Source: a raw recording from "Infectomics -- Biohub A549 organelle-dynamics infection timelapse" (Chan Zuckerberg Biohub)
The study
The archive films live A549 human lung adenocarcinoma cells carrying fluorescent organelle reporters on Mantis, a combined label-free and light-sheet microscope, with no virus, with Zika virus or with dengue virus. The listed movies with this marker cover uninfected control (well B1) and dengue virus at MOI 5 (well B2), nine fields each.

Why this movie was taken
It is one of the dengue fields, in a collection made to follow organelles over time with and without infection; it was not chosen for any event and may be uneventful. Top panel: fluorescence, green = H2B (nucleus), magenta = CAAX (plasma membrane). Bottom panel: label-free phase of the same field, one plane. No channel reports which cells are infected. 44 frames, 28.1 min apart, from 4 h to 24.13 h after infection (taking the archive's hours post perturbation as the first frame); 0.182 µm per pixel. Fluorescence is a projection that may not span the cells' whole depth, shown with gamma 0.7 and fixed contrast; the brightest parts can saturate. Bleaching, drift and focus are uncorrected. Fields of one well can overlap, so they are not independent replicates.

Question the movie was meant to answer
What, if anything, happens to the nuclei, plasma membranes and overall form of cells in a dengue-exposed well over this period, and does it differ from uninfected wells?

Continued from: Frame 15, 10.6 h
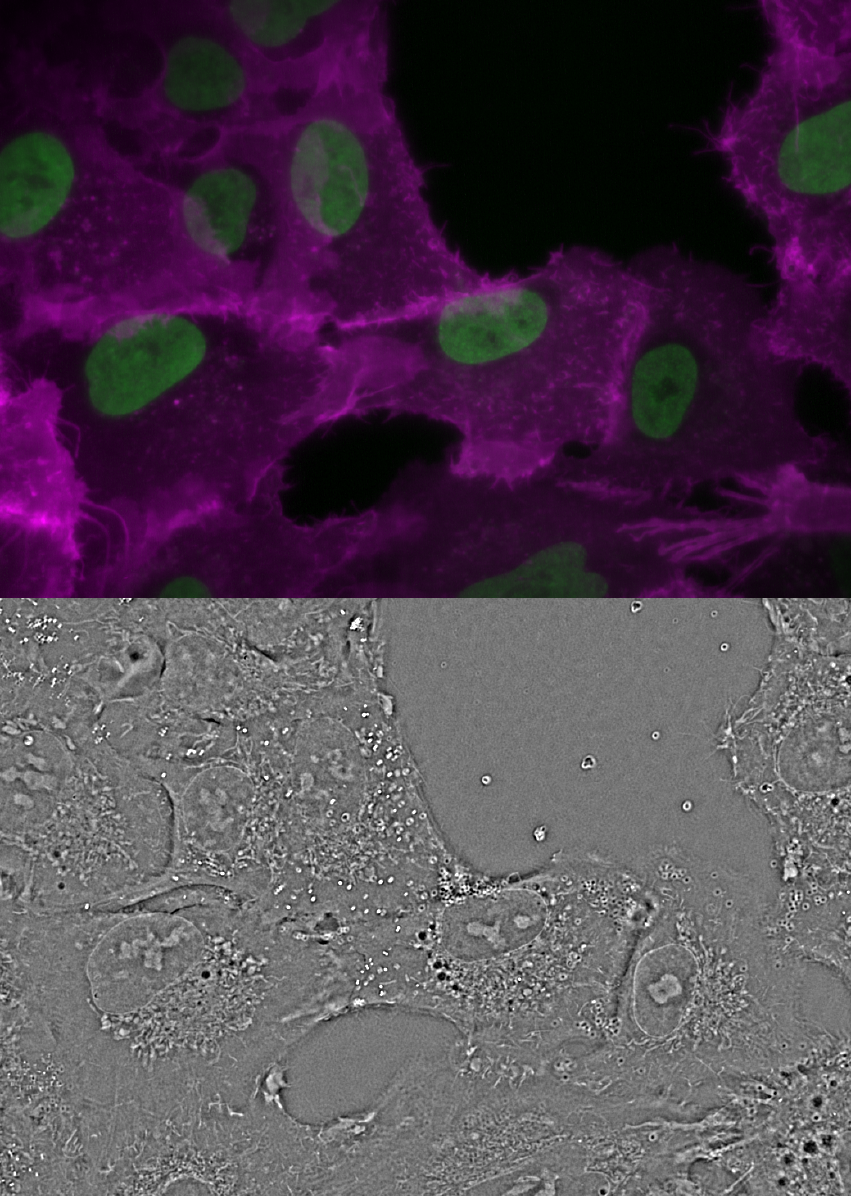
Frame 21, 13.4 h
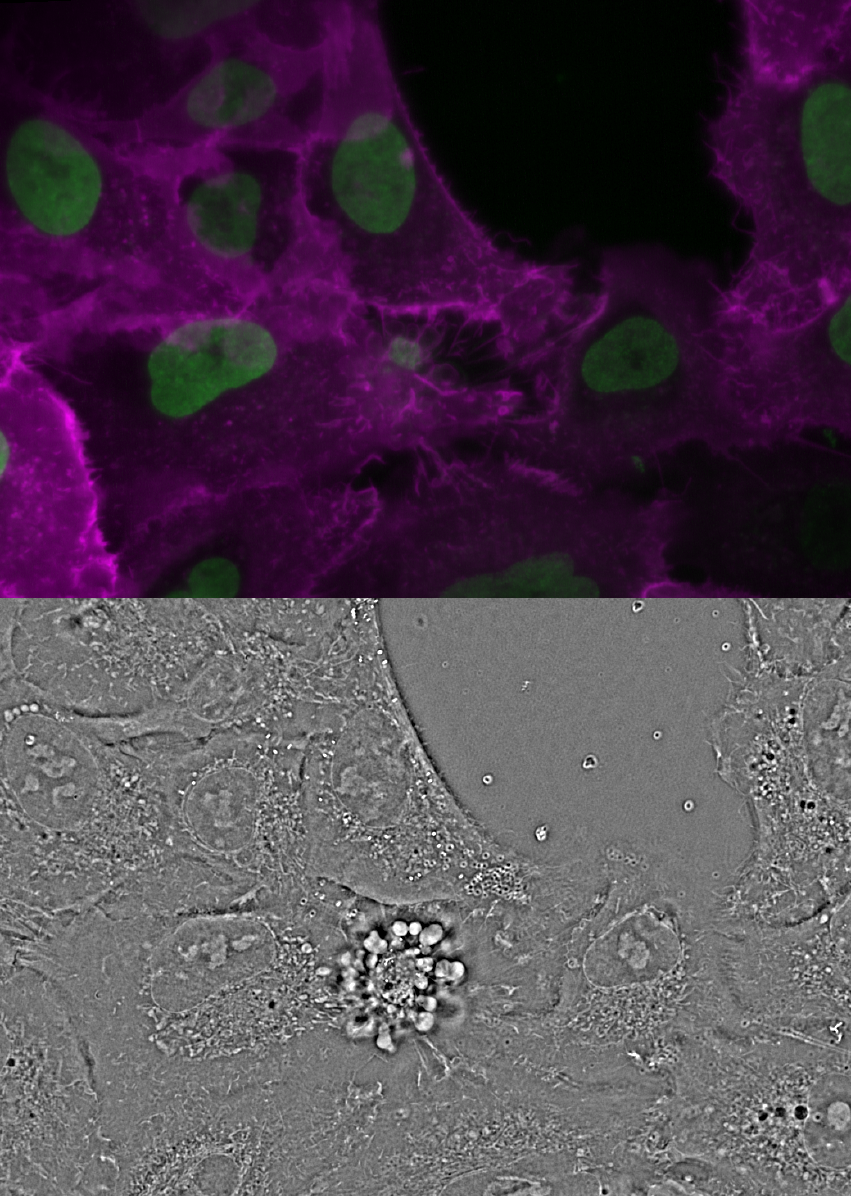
The central cell has collapsed and is probably dying by apoptosis. Through 12.9 h it stayed spread, with a smooth nucleus and visible nucleoli, and a ruffle that pushed into the hole below by 12.0 h helped shrink that hole. By 13.4 h it had contracted into a knot of large, refractile blebs. Its H2B is now a compact body about 5–6 µm wide, down from a nucleus about 22 by 13 µm, suggesting pyknosis, although rounding could have lifted some chromatin out of the projected volume. Strong actomyosin contraction would explain the blebs and the CAAX-lined retraction fibres left around it; in other cells, caspase cleavage of ROCK1 drives both the contraction and the blebbing of apoptosis (PMC8087448). Mitotic rounding fits this shrunken nucleus poorly.

The neighbours remain spread with intact nuclei. The broad left cell's nucleus had already moved about 9 µm toward the site before the collapse, and the right-hand neighbour's had turned.

In A549 cells, dengue-induced death was reported to become prominent only around 48 h (PMC3817122); one death here cannot separate infection from spontaneous death or light stress.

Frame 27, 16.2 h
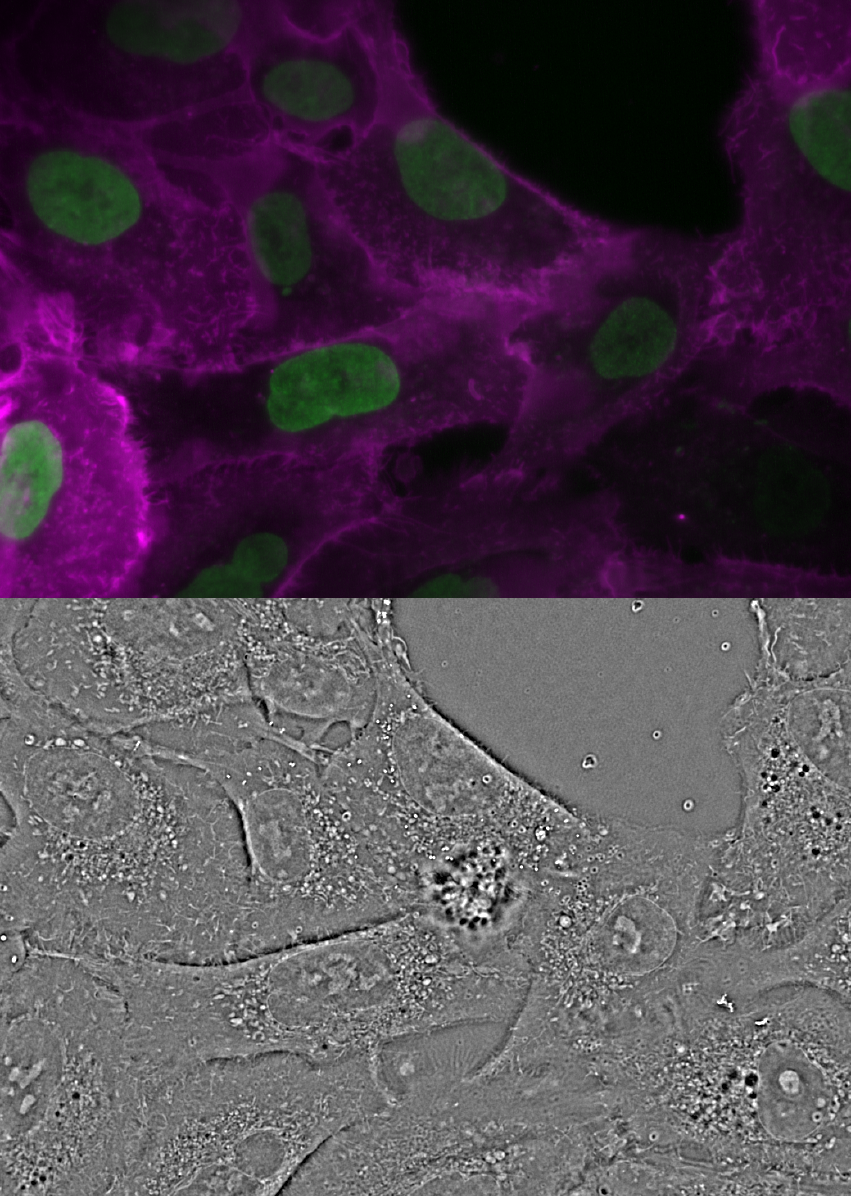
The neighbours are closing over the ground vacated by the central cell, while its remains stay compact on top of them. Within half an hour of the collapse, the retraction fibres had gone and CAAX-labelled sheets covered most of the site. The blebbed ball shrank from about 25 to 15 µm by 14.3 h and has not respread or produced daughters, strengthening the case for death over mitosis. It also shifted up to about 20 µm between frames, so it is only loosely held. Its H2B faded through a diffuse patch to below visibility, through either chromatin breakdown or lifting out of the imaged volume. This resembles apoptotic extrusion in other epithelia; engulfment is not evident.

The broad left cell led the filling: its nucleus travelled about 23 µm toward the site, and nearby nuclei moved roughly 6–14 µm the same way, while debris in the gap stayed put. Along that gap, cells have advanced behind a smooth, CAAX-rich edge, probably under tension. One lens-shaped opening remains below.

A strongly CAAX-labelled cell is entering behind the broad left cell. Its H2B is also brighter than the residents', so it has probably come from outside the imaged area and bleached less.

A small H2B body beside one sister nucleus is probably a micronucleus. Other visible nuclei remain unfragmented, so no spreading, dengue-specific injury is apparent.

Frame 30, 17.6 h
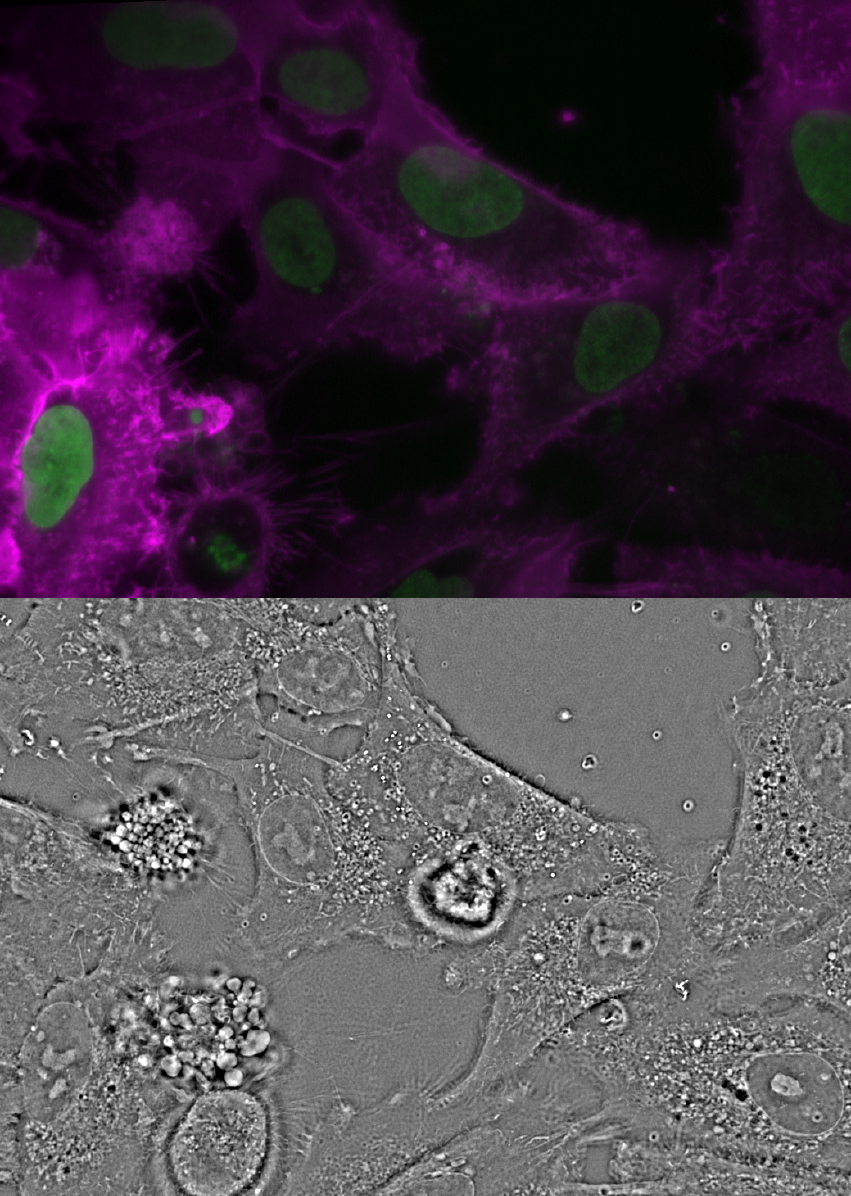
Two more cells have collapsed within one frame interval, probably by apoptosis. The cell that had spread beneath the central remains, probably the broad left cell, and the large cell above it were flat with unfragmented nuclei at 16.6 h, although the former's chromatin was already speckled and its cleft deeper. By 17.1 h both were blebbed clusters; H2B was reduced to a faint patch in one and scattered bits in the other. Abrupt actomyosin contraction drew the former's body some 35 µm back from where its nucleus had been, left CAAX-labelled fibres across bare substrate and undid much of the earlier closure. The central cell's own remains loosened at 16.6 h and showed small H2B puncta, fitting chromatin fragmentation, before compacting into a smooth ball by 17.6 h.

The CAAX-bright neighbour is advancing, its nucleus about 5 µm closer to the loss, and a CAAX-rich pocket now surrounds a 2 µm H2B body, possibly early engulfment of debris.

A cell below has instead rounded smoothly by 17.6 h, with radiating retraction fibres and clumped H2B, so it is probably entering mitosis.

Three clustered deaths weaken my view that injury is not spreading, but infection, light stress and neighbour effects remain inseparable without the control.

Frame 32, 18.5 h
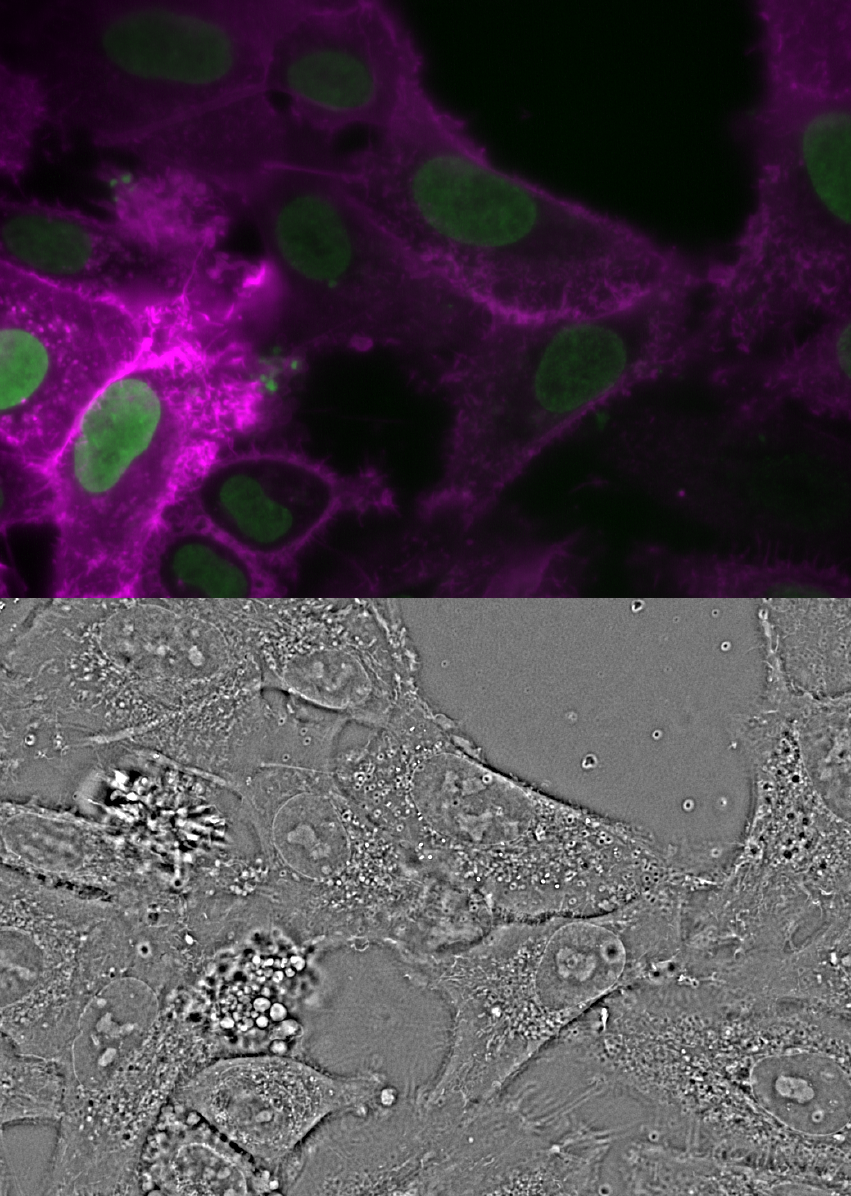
The rounded cell has divided, confirming mitosis. By 18.0 h its H2B had separated into two bar-like masses about 12 µm apart, each in its own CAAX-lined compartment, fitting telophase with cytokinesis well advanced. Blebs around them probably reflect uneven cortical contraction. By 18.5 h both chromatin masses had decondensed into smooth nuclei, and the upper daughter was respreading with a tapered arm. So at least one cell in this well can still divide.

The CAAX-bright neighbour is refilling the ground left by the deaths, its nucleus advancing about 12 µm, and a second bright cell has entered along its upper border. At that border a dense, blebby knob rose by 18.0 h and had flattened into a leading edge by 18.5 h, probably the second cell's. More cells followed, and the lower opening narrowed. The CAAX pocket has gone and H2B bits lie at the first bright cell's margin, so my suggestion of engulfment is not supported.

The central cell's remains, a refractile ball until 18.0 h, are now a faint patch, probably from lysis after apoptosis, although uptake or partial detachment is possible. The other two collapsed cells have not recovered. Dengue's role remains unresolved.

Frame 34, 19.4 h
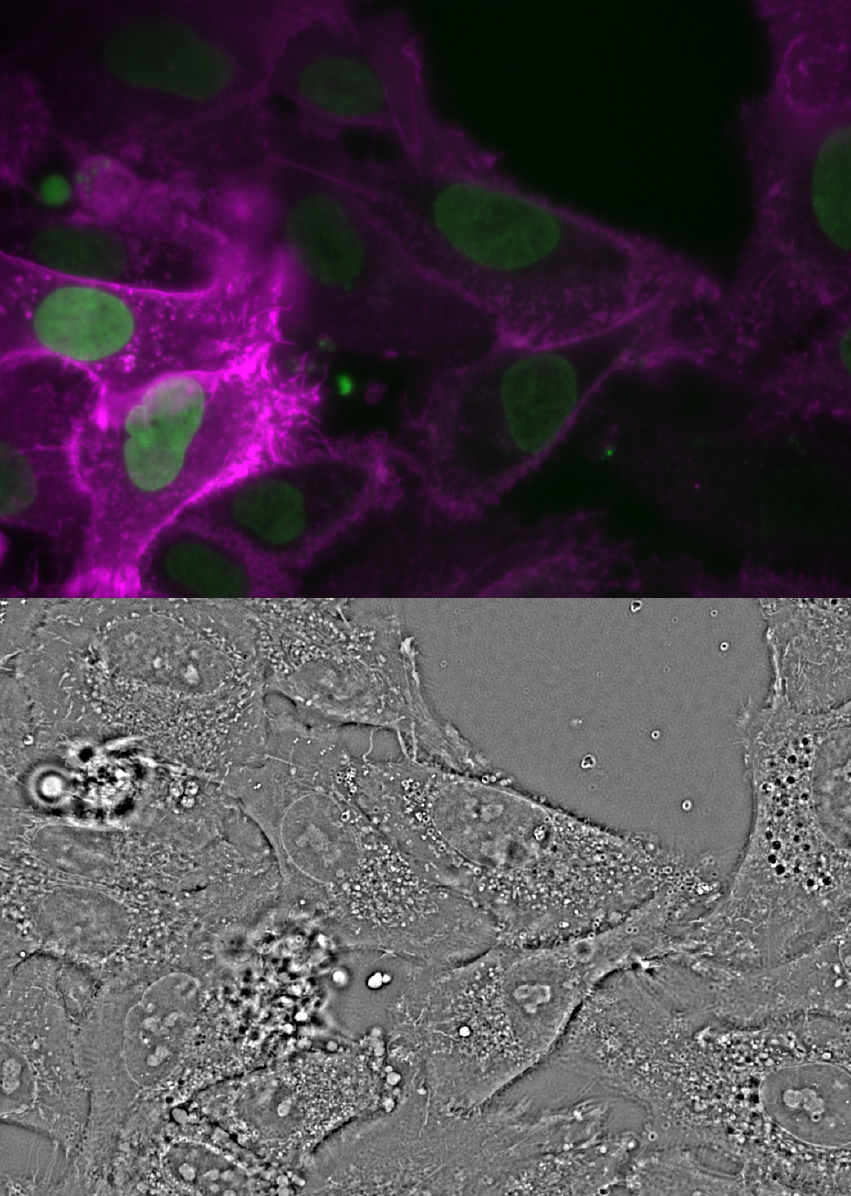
Two CAAX-bright cells are now advancing side by side into the ground left by the deaths. The upper cell's nucleus has moved roughly 14 µm and the lower one's about 9 µm, while debris on the open substrate stayed put, so this is real migration. By 19.4 h their shared front has changed from dense folds to a broad fringe of filopodium-like processes, some possibly retraction fibres. The cell opposite has moved its nucleus about 9 µm inward, and the upper daughter has flattened and widened, keeping blebs at its tip; together they narrow the opening. The lower bright nucleus, a smooth oval two hours ago, has gained a notch, perhaps squeezed by neighbours or cytoskeletal tension.

The upper collapsed cell is breaking down further: a smooth refractile sphere appeared beside it by 19.0 h and contains compact H2B by 19.4 h, fitting an apoptotic body. The lower remains shifted roughly 7 µm with the front, and an H2B fragment now lies ahead of it, probably pushed or shed rather than engulfed. No further cell collapsed, and dengue's role remains unresolved.

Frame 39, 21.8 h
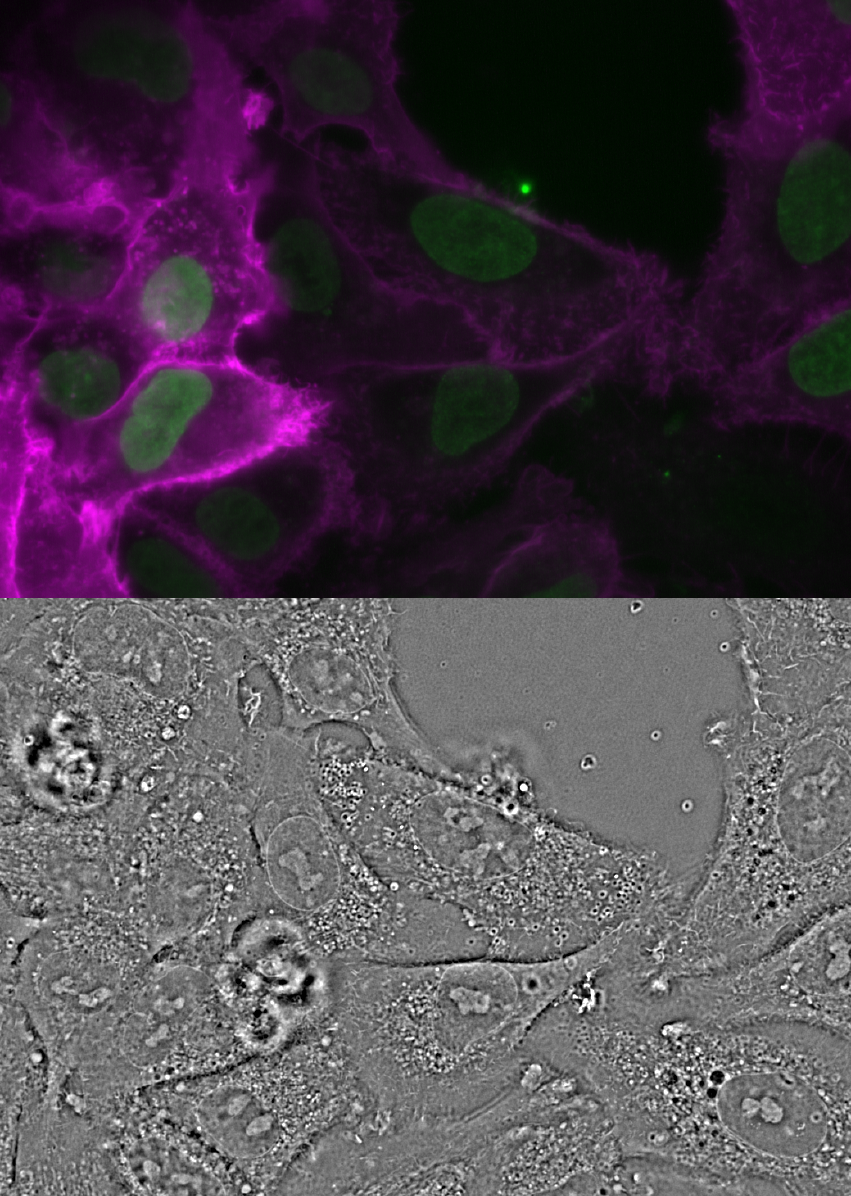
The survivors have restored a nearly continuous sheet over the ground lost to the deaths. The opening between the lower CAAX-bright cell and the cell opposite was closed by about 20.9 h. The two bright cells no longer advance together: the upper one sent a broad sheet toward the cells above, and its nucleus moved about 18 µm and turned. The lower nucleus stayed put as its notch became shallower, suggesting eased deformation, while its filopodial fringe narrowed to a CAAX-rich tip. A follower's nucleus moved about 18 µm in behind them, fastest after 20.9 h.

An H2B fragment overlapped the lower cell's tip at 19.9 h, then faded by 20.9 h. That reopens the possibility of engulfment, which I had thought unlikely, though loss from the imaged volume fits too. H2B also disappeared from the upper remains. The upper daughter lost its tip blebs, indicating postmitotic recovery.

H2B-bearing debris appearing at the large gap's edge probably drifted in, since the nucleus beside it is intact. No further cell collapsed, arguing against rapidly spreading death here without excluding infection.

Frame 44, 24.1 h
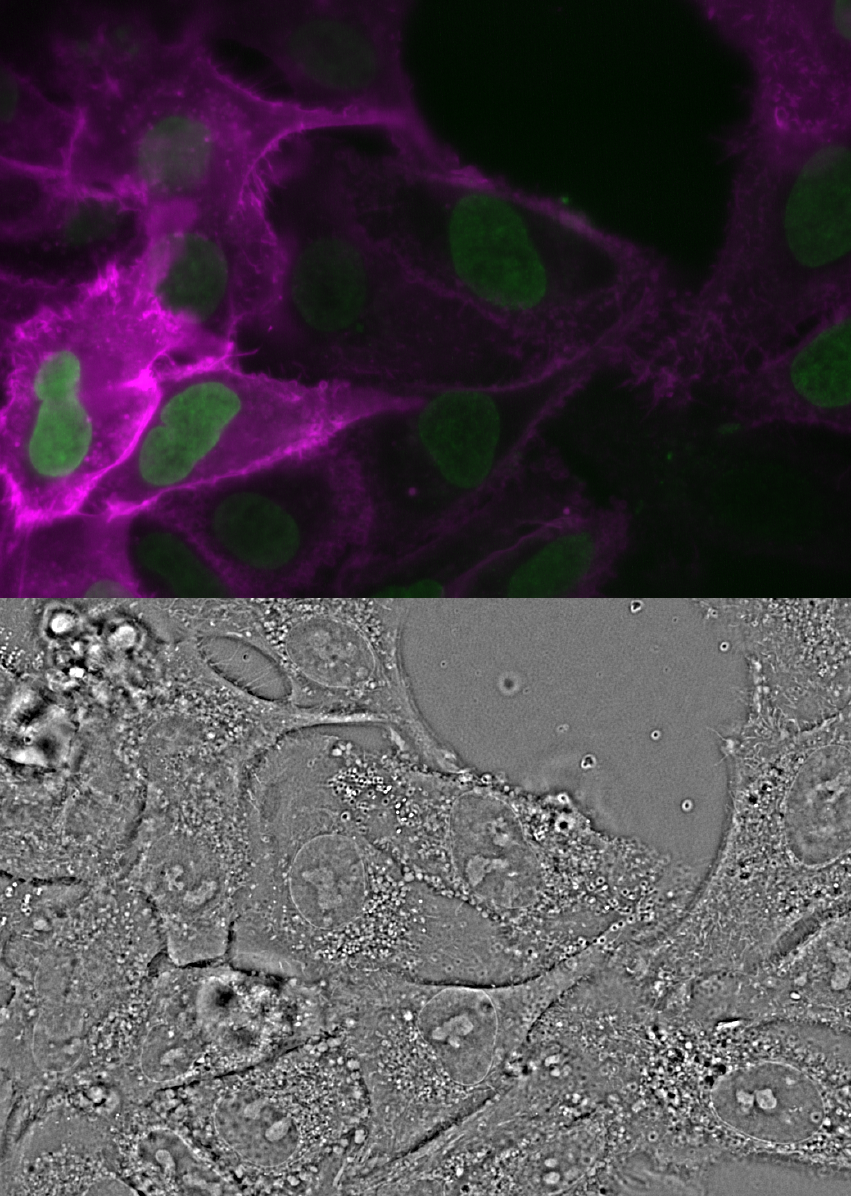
The sheet keeps exchanging positions, while a fourth cell has probably died. The formerly advancing upper CAAX-bright cell moved its nucleus about 26 µm away from its partner, toward the cells above. Its follower moved about 28 µm into that space, and another CAAX-bright cell entered behind a ruffled, spiky front. By 24.1 h, smooth concave edges beside the large gap and a lens-shaped opening suggest membrane stretched between adhesions.

The lower bright cell drew its fringe into a long taper. Its nuclear notch is still visible but no deeper, so the partial easing has held. The newcomer's nucleus is pinched, without mitotic condensation, probably by cytoskeletal confinement or an existing lobed shape.

At upper left, where a flat cell showed nucleoli at 21.8 h, a refractile blebbed cluster appeared by 23.7 h and H2B became faint. Apoptosis is likely, although displaced debris could contribute. The older lower remains lost refractility, consistent with lysis. This weakens my argument against continuing death, but most nuclei stay intact; attributing injury to dengue still needs the uninfected wells.

